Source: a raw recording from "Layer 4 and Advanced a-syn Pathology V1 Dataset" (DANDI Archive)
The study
Alpha-synuclein preformed fibrils, which seed Lewy-like aggregates, were injected into mouse primary visual cortex (V1), and neuronal calcium was imaged there in vivo: layer 4 at 3-6 months after injection, and other mice at an advanced stage.

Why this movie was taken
It is one of many recordings collected to follow V1 activity; nobody chose it for what it shows. Live Scnn1a-Cre:GCaMP8s mouse 1101, 6 months after injection; the file does not say whether it received fibrils or was a control. The run is labelled DG, read as drifting gratings; stimulus times are not stored. Two-photon imaging of GCaMP8s, targeted mainly to layer 4 excitatory neurons, brighter when they fire; aggregates are not labelled. Left: fluorescence, fixed contrast. Right: same field, dF/F against each pixel's 30th percentile in this clip, smoothed, black 0% to white +75%; falls below baseline are not shown, fine speckle is noise and embossed edges are tissue motion. 150 frames, 0.4 s apart (10 Hz raw, 4 averaged), 0 to 59.6 s, excerpted from raw frames 794-1393 of 1500. Rigidly aligned (largest shift 5 px); bleaching not corrected. Scale not recorded; orientation may be rotated or mirrored.

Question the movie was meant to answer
Which cells in this field change in calcium signal during the visual stimulation run, when, and are any changes shared between cells?

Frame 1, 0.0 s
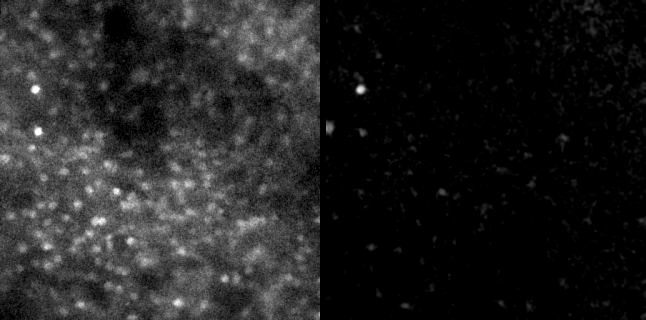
The tissue is layer 4 of mouse visual cortex, where excitatory neurons receive thalamic input from the eye, excite one another and pass the signal mainly to layers 2/3. When such a neuron fires, calcium enters through voltage-gated channels and binds GCaMP8s, which brightens quickly and fades over several hundred milliseconds, so each 0.4 s frame reports recent spiking rather than single spikes. Drifting gratings normally recruit neurons by orientation and direction, while arousal and recurrent input can move many cells together. The study asks whether alpha-synuclein seeding alters this activity, but this mouse's treatment is unknown and aggregates are invisible here.

The population is mostly near baseline now. Many small labelled somata crowd one half of the field, yet few rise in dF/F. One of the two brightest neurons near the lateral edge is clearly elevated, and another source at the field margin is moderately so. Its similarly bright neighbour barely exceeds its own baseline, so its brightness probably reflects high resting calcium, sustained firing or strong expression. In the close-up, only a few somata show faint rises, close to noise. The dim central zone probably lies under a vessel or has fewer labelled cells; its darkness does not show that neurons there are silent.

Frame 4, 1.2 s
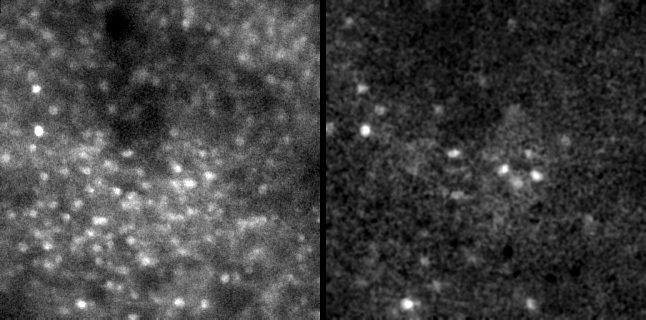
A sparse subset of layer 4 neurons has begun firing together, on top of a shared rise across the field. Somata and diffuse signal start in the same step: by 0.8 s several cells already stand about 20-27% above their surroundings, and by 1.2 s they have roughly doubled. They form a loose cluster bordering the dim zone, another cell at that border and two near the far margin. Onsets within one or two frames suggest a common drive, probably thalamic input after a grating change, amplified by recurrent excitation; an arousal shift could do the same, and stimulus times are missing.

The glow is stronger around the active cluster, as expected from dendrites, axons and out-of-focus cells. Elsewhere it lifts dim and crowded tissue by a similar fraction, about 20%, whereas stray screen light would add the same amount everywhere. Summed neuropil calcium therefore fits better, and jGCaMP8 sensors are known for strong neuropil signals (PMC10060165). The local peaks remain the secure cellular responses.

The two bright lateral neurons diverge: one decays while its neighbour climbs steadily from 0.4 s. That neighbour is therefore not simply a static bright cell, and it starts before the group.

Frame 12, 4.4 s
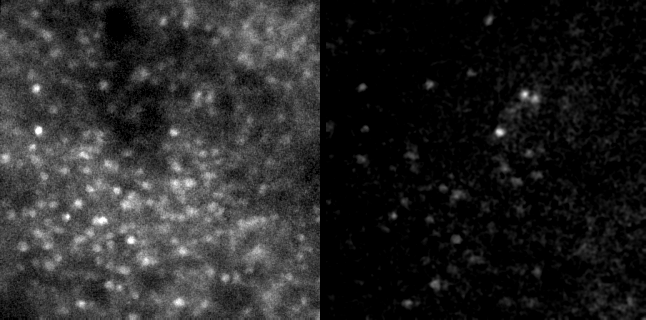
Activity passes from the first group of layer 4 neurons to a different small set, so the population does not simply switch on and off together. The cell at the dim-zone border and the margin neuron active at 1.2 s fade first. Nearby cluster cells decline more slowly, staying weakly elevated to 4.0 s, longer than GCaMP8s decay after one brief burst, so they probably kept firing at a lower rate. Two more neurons toward that margin join at 1.6 s and then subside.

Another border neuron rises by 2.4 s, dips, and peaks at 4.4 s, while two adjoining cells beside the dim zone, silent at 3.6 s, build over the two steps to 4.4 s. This handover could reflect differently tuned cells responding to successive gratings or grating phases, or a shift in recurrent activity; it cannot be assigned without stimulus times. Responsive cells clearly lie beside the dim zone.

The shared glow drains away, mostly after 2.4 s, while these new cells rise, so their responses are separable from it. The steadily climbing lateral neuron also falls back towards baseline.

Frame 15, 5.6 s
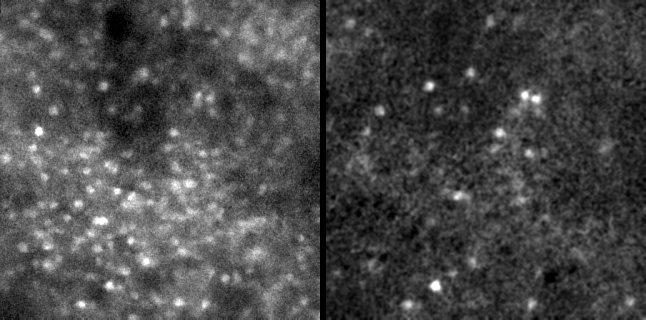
A second recruitment wave is building in layer 4, and this time individual neurons lead the shared rise. The adjoining pair beside the dim zone stays active, its second member catching up with the first, while the nearby border neuron declines only partly. From 4.8 s a neuron across the dim zone and one near the far margin climb steadily, both strong by 5.2 s; other scattered cells follow, including one in the crowded region at 5.6 s. Such sustained or ramping calcium suggests continued firing rather than one brief burst.

The diffuse signal creeps up from 4.8 s, then jumps between 5.2 and 5.6 s by about 12% in dim and crowded tissue alike. Cells already rising therefore cannot be explained by that jump. A fractional rise of this kind fits summed neuropil activity, perhaps with arousal, better than stray light adding a constant. The staggered onsets fit differently tuned neurons joining during one grating, or recurrent spread, but neither can be tested here. Participation stays selective: a previously elevated cell in the crowded region and the upper bright lateral neuron fall as others rise.

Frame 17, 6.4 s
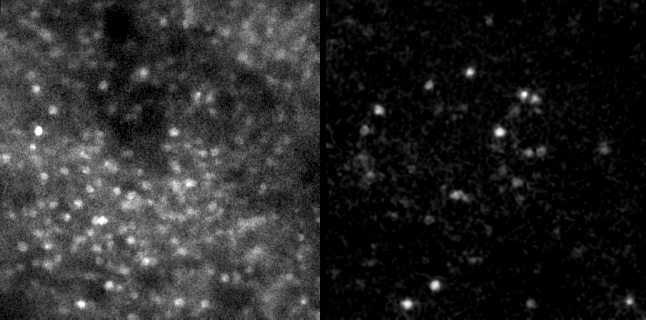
Layer 4 activity narrows to a small set of neurons that keep firing as the shared signal collapses. The diffuse rise falls sharply by 6.0 s and is almost gone by 6.4 s, yet the border neuron beside the dim zone strengthens again. A cell in or beside that zone, one near the bright lateral pair and another near the far margin also climb. Their rises against the falling background must be local, probably reflecting continued or renewed spiking.

Recruitment is again a handover: the second member of the adjoining pair and the neuron across the dim zone fade first, while a weaker cell joins its already active neighbour in the cluster. Different tuning, adaptation or shifting recurrent input could produce these separate time courses.

The glow lasts much less long than the first one and falls by a similar fraction everywhere. This fits brief neuropil input ending, which a fast sensor such as GCaMP8s can follow, and makes a sustained arousal change less likely as its sole cause.

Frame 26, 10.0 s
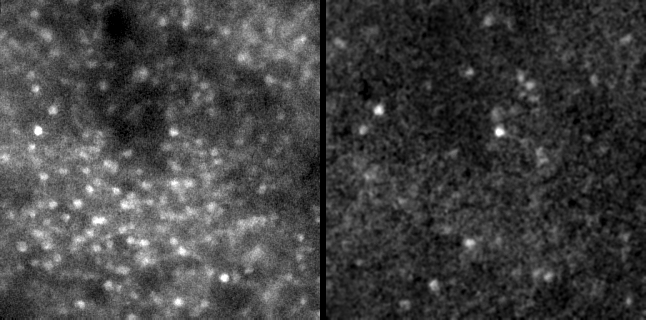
Layer 4 output is now carried by two persistent neurons while most of the previous set falls silent. The border neuron stays strongly elevated throughout, and the neuron near the bright lateral pair recovers from a dip at 7.2 s, is strong by 8.0 s and remains so. Calcium held this long implies repeated spiking, perhaps from sustained preferred input or recurrent support. The adjoining pair and the far-margin neurons fade over seconds, as expected if their firing declines or stops.

New cells enter separately. A neuron toward the far margin is distinctly brighter in raw fluorescence by 9.6 s and still bright at 10.0 s; its modest dF/F suggests a high baseline, probably because it is active through much of the clip. Another in the crowded region rises abruptly between 9.6 and 10.0 s.

The shared glow appears at 7.6 s, vanishes by 8.0 s and returns by 8.8 s without matching somatic recruitment. It still rises by about 10-14% of local fluorescence in both dim and crowded tissue, so neuropil activity fits better than added light. In mouse V1, neuropil is coherent over hundreds of micrometres and largely filtered out of somatic output (PMC5519560).

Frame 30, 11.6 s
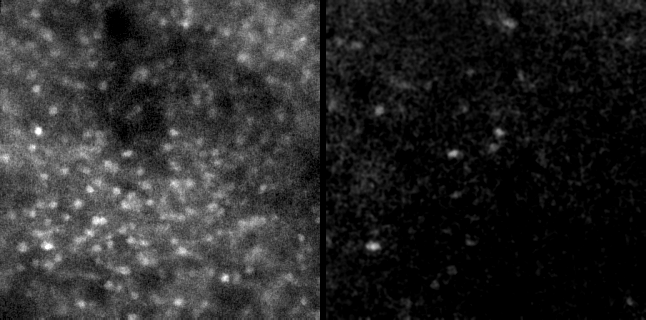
Layer 4 hands activity over again: the two persistent neurons wind down as a few others start. The border neuron stays strong to 10.8 s and then fades by 11.6 s, while the neuron near the bright lateral pair declines from 10.4 s. Both fit firing that slows after a sustained response, through a stimulus change, adaptation or loss of recurrent support. The crowded-region cell behaves differently. It loses about a quarter of its local signal within 0.4 s of its 10.0 s peak and about half by 10.8 s, then fades slowly, as expected after a burst followed by weaker firing.

At 11.2 s a neuron at the dim-zone edge brightens, together with one in the lateral crowded region; both are strong by 11.6 s, when a weaker cell beside the border neuron joins. Their near-shared onset suggests common input, but two cells could also coincide by chance.

The shared signal falls, flickers up at 11.2 s and falls again, unevenly across the field. This background exaggerates the somatic declines but cannot produce the new cells' rises at 11.6 s.

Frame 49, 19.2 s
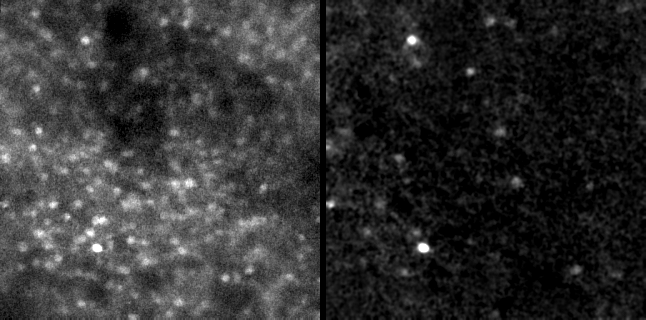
Layer 4 moves from scattered, moderate activity to strong firing in a few neurons. The dim-zone-edge and lateral crowded-region cells weaken by 12.8 s and are near baseline by 15.2 s, although the first revives briefly at 13.6 s as several other neurons rise. A neuron next to the lower bright lateral cell turns on in that step, is nearly lost at 15.2 s and is active again at 16.8 and 18.0 s, so it probably fires in separate bouts.

At 16.8 s about a dozen neurons spread over the field brighten within one 0.4 s step, more than independent onsets should give, so they probably share an input. Two of them, one inside the dim zone and one in the crowded region, climb strongly together to 18.0 s, then diverge. The first fades by 19.2 s while the second stays among the strongest responses so far, implying intense, continuing spiking. A third, across the dim zone's darkest part, joins only after 18.0 s. Different tuning or recurrent input could separate them.

The border neuron stays weakly elevated throughout, so its earlier fade was partial. The shared glow also jumps at 16.8 s but is gone by 18.0 s, so it cannot explain these later peaks.

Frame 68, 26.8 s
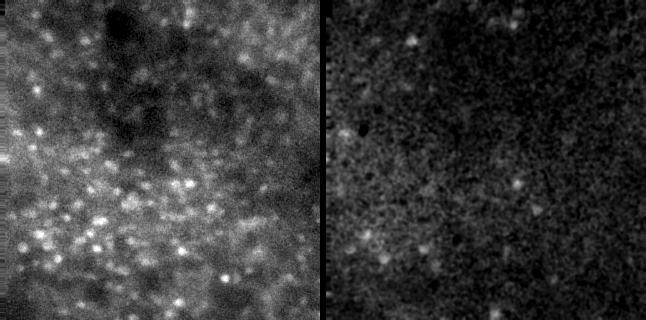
Layer 4's strongest responder winds down over several seconds while other neurons join for brief or longer bouts. The intense crowded-region cell stays strong to 23.6 s, then weakens unevenly and is only faint by 26.8 s. GCaMP8s clears faster than this, so its firing probably tapered through adaptation or loss of drive. The neuron across the darkest part of the dim zone also declines, with a slight recovery at the end.

At 21.2 s at least four other somata rise together, two of them in the crowded region; those two are near baseline by 23.2 s, fitting a short shared input. A pair near the tissue margin beyond the dim zone instead stays active in shifting proportions to 25.6 s. At 24.4 s a neuron at the opposite margin turns on abruptly, a second follows there at 24.8 s, and a crowded-region cell is up by then too.

The late glow raises sparse and crowded tissue by a similar fraction. A uniform stray-light offset should raise dim tissue proportionally more, so neuropil activity fits better, although the field shifts at 26.8 s and motion may contribute.

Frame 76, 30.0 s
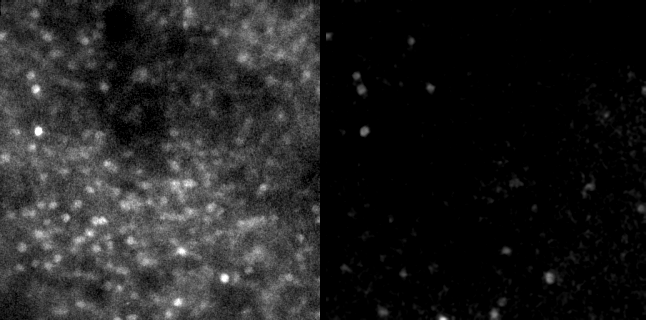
Layer 4 fires a brief group burst, then activity thins to a few longer-lasting responders. At 27.2 s several crowded-region somata rise together with cells beside the dim zone and near the lateral edge. Most weaken by 28.0 s, as expected after a short shared input. The cell beside the upper dim zone and a crowded-region neuron fade more slowly, probably because some spiking continued. The burst follows the field shift at 26.8 s, so body movement and arousal could have contributed, though behaviour is unrecorded.

The lower bright lateral neuron runs opposite to the group. It has been at or below baseline, and dimmer in raw fluorescence, since about 14 s, and it turns on between 29.2 and 29.6 s. A pause that long is not a focal shift at 27 s; the neuron probably resumed firing after seconds of low activity.

The shared signal drains by 28.8 s, returns faintly at 29.6 s and drops again at 30.0 s. Both lateral neurons, a dim-zone-edge cell and far-margin cells remain elevated through that loss, so their activity is locally distinct.

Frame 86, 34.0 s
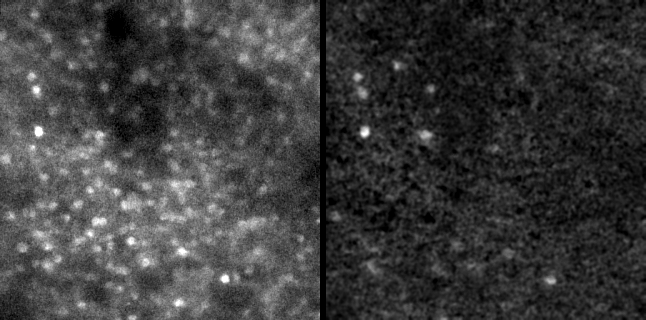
Layer 4 activity stays confined to a few lateral and margin neurons until a broad rise returns at 34.0 s. The upper bright lateral neuron fires first, rising by 30.4 s and peaking at 30.8-31.2 s, when a second soma overlapping its edge also lights up; both decline over the next two seconds. Their immediate neighbour stays moderately elevated. The lower lateral neuron weakens slightly around that peak, then recovers and is strongest at 34.0 s. These cells follow different courses, but one shallow dip during tissue motion is too little to show that they oppose each other.

Several crowded-region cells brighten faintly around 31.2 s and are almost gone by 32.0 s, fitting a weak, short input. A far-margin neuron fades by 33.2 s and reappears at 34.0 s.

At 34.0 s a neuron at the dim-zone border, barely hinted at before, stands out above the glow, as does another beside the upper dim zone. The glow again grows in proportion to local fluorescence, which favours neuropil activity over a uniform light offset, but a concurrent field shift limits that inference.

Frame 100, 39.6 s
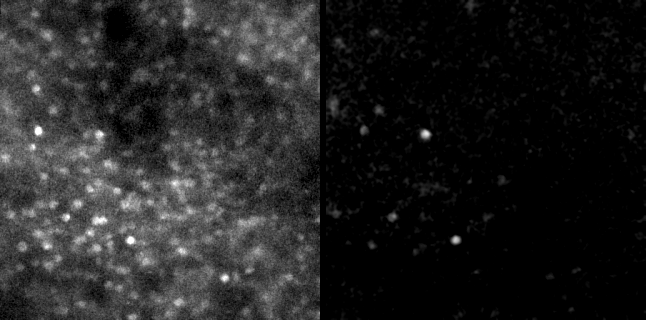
Two layer 4 neurons carry sustained activity through this interval, on different schedules. The dim-zone border neuron brightens by 34.8 s and is strongest around 36.8 s, then holds near that level. A crowded-region neuron starts faintly at 34.8 s, dips, climbs steadily from 35.6 s and plateaus at 38.0-38.8 s. Both grow while the shared glow is absent at 36.0-36.8 s, so their rises are local and probably reflect accumulating calcium from continued spiking. Their unequal onsets but overlapping plateaus fit similar preferred input or mutual excitation, which this movie cannot separate.

The lower bright lateral neuron dips by 36.0 s and fires again at 37.2 s, together with a nearby cell. Both remain elevated at 38.8 s, beyond most of the returning glow, suggesting a short shared drive. The upper lateral neurons instead fade, and several weak crowded-region responses at 36.0 s do not last.

By 39.6 s the two main responders are declining but still active, partly exaggerated by a falling background, while another crowded-region cell appears despite that fall.

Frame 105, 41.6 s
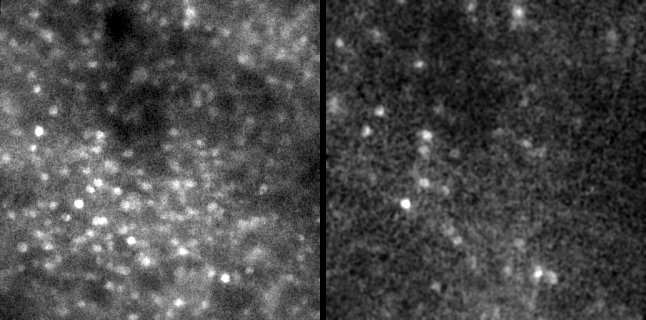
Layer 4 hands activity from its two long-lasting responders to a larger group that starts firing within about a second. The dim-zone border neuron stays strong until 41.2 s. By 41.6 s it weakens, while its crowded-region partner, fading from 41.2 s, is faint. Both fall against a rising background, so their firing has probably slowed.

Recruitment is staggered. The neuron near the far margin with a high baseline rises by 40.8 s and its neighbour by 41.2 s; the neighbour overtakes it at 41.6 s. Another crowded-region neuron goes from faint to the strongest responder between 41.2 and 41.6 s, as expected from a sudden burst, while other cells beside the dim zone and laterally join.

The glow starts in the crowded half at 40.8 s, raising the tissue farthest from the dim zone by about 15% while the opposite edge barely changes, then spreads across the field roughly in proportion to local fluorescence. This favours shared neuropil input, possibly from a stimulus change or arousal, over uniform stray light.

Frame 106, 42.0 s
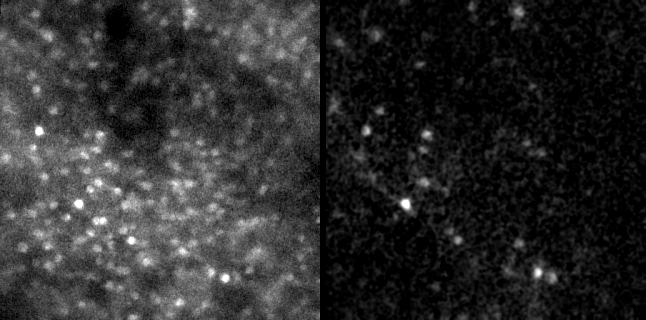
Layer 4's newly recruited group thins to its strongest members as the field-wide rise collapses in one 0.4 s step. The crowded-region neuron that burst at 41.6 s remains the strongest responder, and the far-margin neighbour stays ahead of its high-baseline partner. The two leaders stand even further above their surroundings than before and the partner holds its level, so they probably kept spiking. The lower bright lateral neuron, a cell beside the dim zone and a few crowded-region somata also persist, more weakly.

Other neurons drop out: a cell next to the lower bright lateral neuron loses much of its signal in dF/F and also dims in raw fluorescence, and weaker crowded-region cells nearly vanish. For the faintest, the lost background may explain most of the fall.

The glow disappears almost everywhere at once, faster than most somatic signals decline. It falls by a similar fraction, about 15%, in dim and crowded tissue, so neuropil activity ending quickly fits better than a field-wide light offset switching off. The persisting somata show that the shared signal is not simply the sum of the strongest cells.

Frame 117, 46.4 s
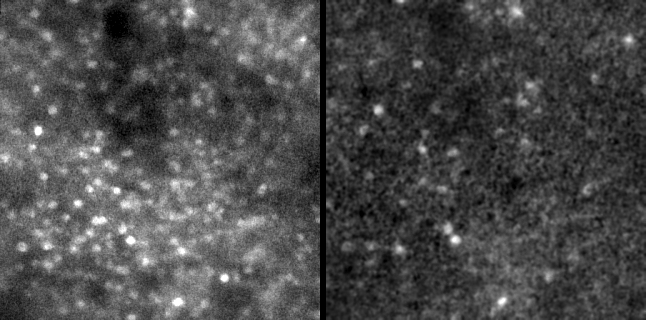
Layer 4 returns its strongest activity to the crowded-region neuron that had shared the long plateau near 38 s, then starts recruiting a scattered group. The neuron that burst at 41.6 s fades from 42.8 s and is faint by 44.0 s, over about the same time as the far-margin neighbour, so both bursts were short. The plateau neuron, only moderate at 42.0 s after its earlier decline, is strong again at 42.8 s and stays so to 45.6 s, which implies a second bout of repeated spiking. It falls by 46.4 s against a rising background, so its firing has probably slowed. The cell touching it appears only from 44.8 s and is clear by 46.4 s.

The lower bright lateral neuron recovers from 44.0 s and peaks at 44.8 s together with the cell next to it. They then part: the bright neuron keeps falling while its neighbour revives by 46.0 s and is stronger at 46.4 s. Shared onset with separate endings fits a common input followed by different tuning or recurrent drive.

At 46.4 s a far-margin neuron brightens in raw fluorescence too, so it is probably firing. The glow returning from near zero at 45.6 s rises by about a fifth of local fluorescence almost everywhere, as shared neuropil activity would.

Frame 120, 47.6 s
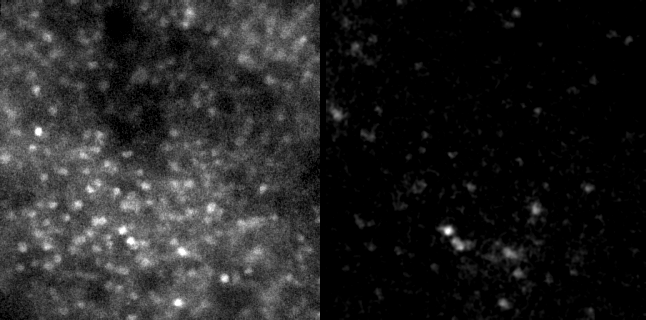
Layer 4 activity passes between two touching crowded-region neurons while a few others join. The newer member of the pair overtakes its partner by 46.8 s and stays strong to 47.6 s, brightening in raw fluorescence as the partner dims. Such opposite changes in touching cells are not shared background; they probably reflect different tuning, or adaptation of the longer-active cell. The partner's signal looks elongated at 47.6 s, so a third neighbour or slight tissue motion may contribute.

Elsewhere in the crowded region, one neuron brightens from 46.8 s and two more by 47.2 s. All three remain clear at 47.6 s, as does a soma at the lateral edge, so they probably fired locally. The cell next to the lower bright lateral neuron fades from 46.8 s, fitting a short burst, whereas the far-margin neuron holds most of its signal and stays bright in raw fluorescence, so it probably kept firing.

The glow thins by 47.2 s, then vanishes almost everywhere within 0.4 s while these somata persist. Its loss is a similar fraction of local fluorescence across most of the tissue, which fits neuropil activity ending quickly better than a light offset.

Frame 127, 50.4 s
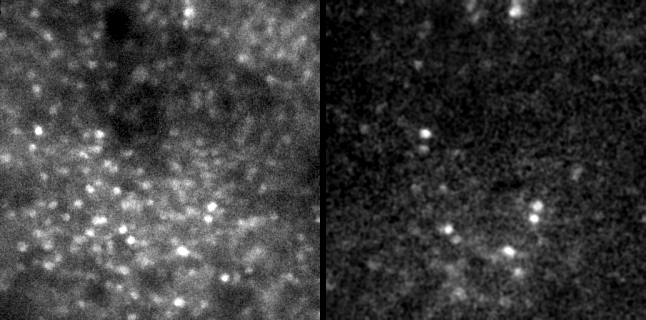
Layer 4 recruits a new group, then reshuffles it within pairs of neighbouring neurons. At 48.4 s two cells beside the dim zone rise, and by 48.8 s a bright lateral neuron and a margin neuron beyond the dim zone are strong. The lateral neuron and one dim-zone cell then wane, fitting short bursts, while the margin neuron stays bright in raw fluorescence, so it probably keeps firing.

Between 49.2 and 49.6 s three neurons start in one step: the dim-zone border neuron that had been active for seconds until 41 s returns beside the other dim-zone cell, the neighbour of an already active crowded-region neuron appears, and another crowded-region neuron doubles its signal. The first two strengthen further at 50.0 s while the shared glow weakens, so their rises are local. Their timing could mean a common drive, or coincidence. The outcomes differ: the older dim-zone cell fades, whereas the crowded-region pair is active together.

The touching pair's newer member remains ahead of its faint partner. Proximity therefore does not impose one time course, consistent with mixed tuning in mouse V1.

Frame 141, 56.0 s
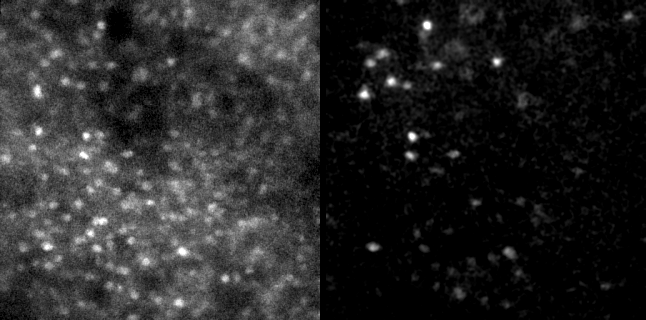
Layer 4 shifts its strongest activity from the crowded region to neurons between the dim zone and the lateral edge. The active crowded-region pair and the margin neuron beyond the dim zone fade over 51.2-54.0 s. At 52.0 s several neurons step up together: one at the dim zone's upper edge, already moderate at 51.2 s, a lateral companion, both bright lateral sites and a cell at the lower border. The upper-edge neuron is still strong at 56.0 s, so it probably keeps spiking. The upper lateral site also stays elevated, mostly through a second soma overlapping the bright one, whereas the lower neuron drops out by 53.2 s. A shared onset thus gives way to separate durations.

Recruitment then widens in steps. Another neuron in this lateral group is clear by 55.2 s, and one across the dim zone stands out by 56.0 s. At the lower border, the neuron strong at 50.4 s wanes and its neighbour takes over by 55.2 s.

These cells strengthen or persist at 56.0 s as the shared glow vanishes, so their activity is local. Similar preferred input or recurrent excitation could link them. Two neighbouring crowded-region cells instead rise at 53.2-54.0 s and fade by 56.0 s.

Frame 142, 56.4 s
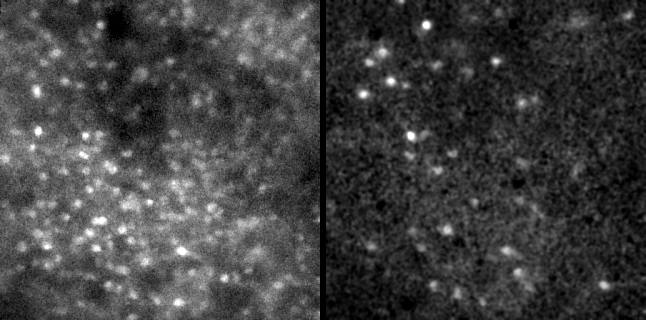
Layer 4 adds a second, scattered group of active neurons while its lateral group keeps firing. A crowded-region neuron that was near baseline 0.4 s ago becomes clearly active, and one near the far margin goes from faint to strong. Both stand well above the surroundings, so they probably fired a burst. Weaker rises in a few crowded-region cells, below the dim zone and in a pair across it could partly be added background.

The dim-zone upper-edge neuron and most of its lateral companions persist. The other cell at the lower border and a lateral crowded-region neuron fade despite the higher background, so their firing has probably slowed. A few small spots stay near or below baseline, perhaps quieter neurons or slight motion.

The glow returns within one frame, raising crowded tissue by about 17% and the darkest dim-zone tissue by about 10%. Stray light would do the reverse, so shared neuropil input is likelier; coincident somatic onsets make some common drive plausible, but one frame cannot settle it.

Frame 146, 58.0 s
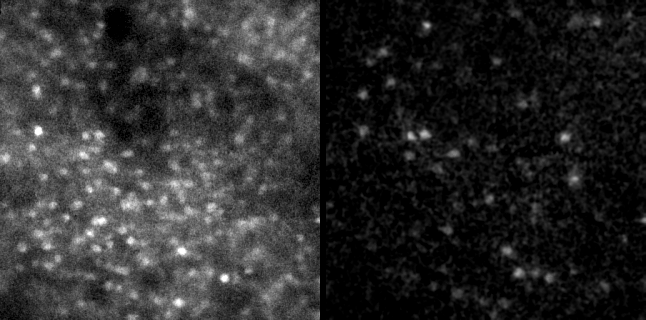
Layer 4 hands its activity from the lateral group back to neurons at the far margin, the opposite side and the lower dim-zone border. The lateral cells weaken from 56.4 s and keep fading, while the upper-edge neuron holds to 57.2 s and has lost over a third of its signal by 58.0 s, so firing has probably slowed at different times. The upper bright lateral site dims in raw fluorescence while the lower neuron reappears only weakly in dF/F.

At the lower border the dominant cell wanes while its neighbour climbs and draws level or slightly ahead. Near the far margin one neuron strengthens by 56.8 s and two neighbours join over the next second, one brightening in raw fluorescence. Two neurons on the side opposite the lateral edge emerge by 57.2-57.6 s. These cells rise or persist as the glow drains to near zero, so they are local, perhaps sharing input. A crowded-region neuron appears at 57.2 s and has halved by 58.0 s, fitting a brief burst.

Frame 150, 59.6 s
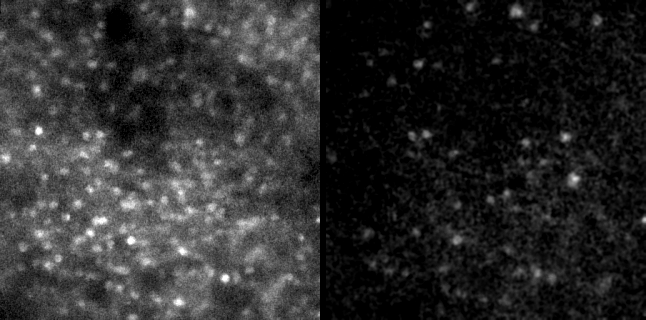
Layer 4 ends the clip with another partial handover. A neuron at the tissue margin beyond the dim zone turns on at 58.4 s and stays bright in raw fluorescence through 59.6 s, while the two neurons opposite the lateral edge stay active and one strengthens, so all three probably kept spiking. A cell below the dim zone instead peaks at 58.4 s and is faint by 59.6 s, fitting a brief burst. The far-margin group and lower-border pair decline at different rates, and both bright lateral neurons fall to near baseline together. At 59.6 s a crowded-region neuron and another beside the upper dim zone brighten.

The glow rises modestly at 58.4 s, by about 7% of local fluorescence across most of the field, and is gone by 58.8 s, fitting brief neuropil input better than a light offset. Its faint return at 59.6 s is uneven, leaving the darkest tissue almost unchanged, which fits an offset even less.

Overall, activity was sparse and staggered, with occasional shared onsets. Without stimulus times or treatment, neither tuning nor pathology can be assigned.

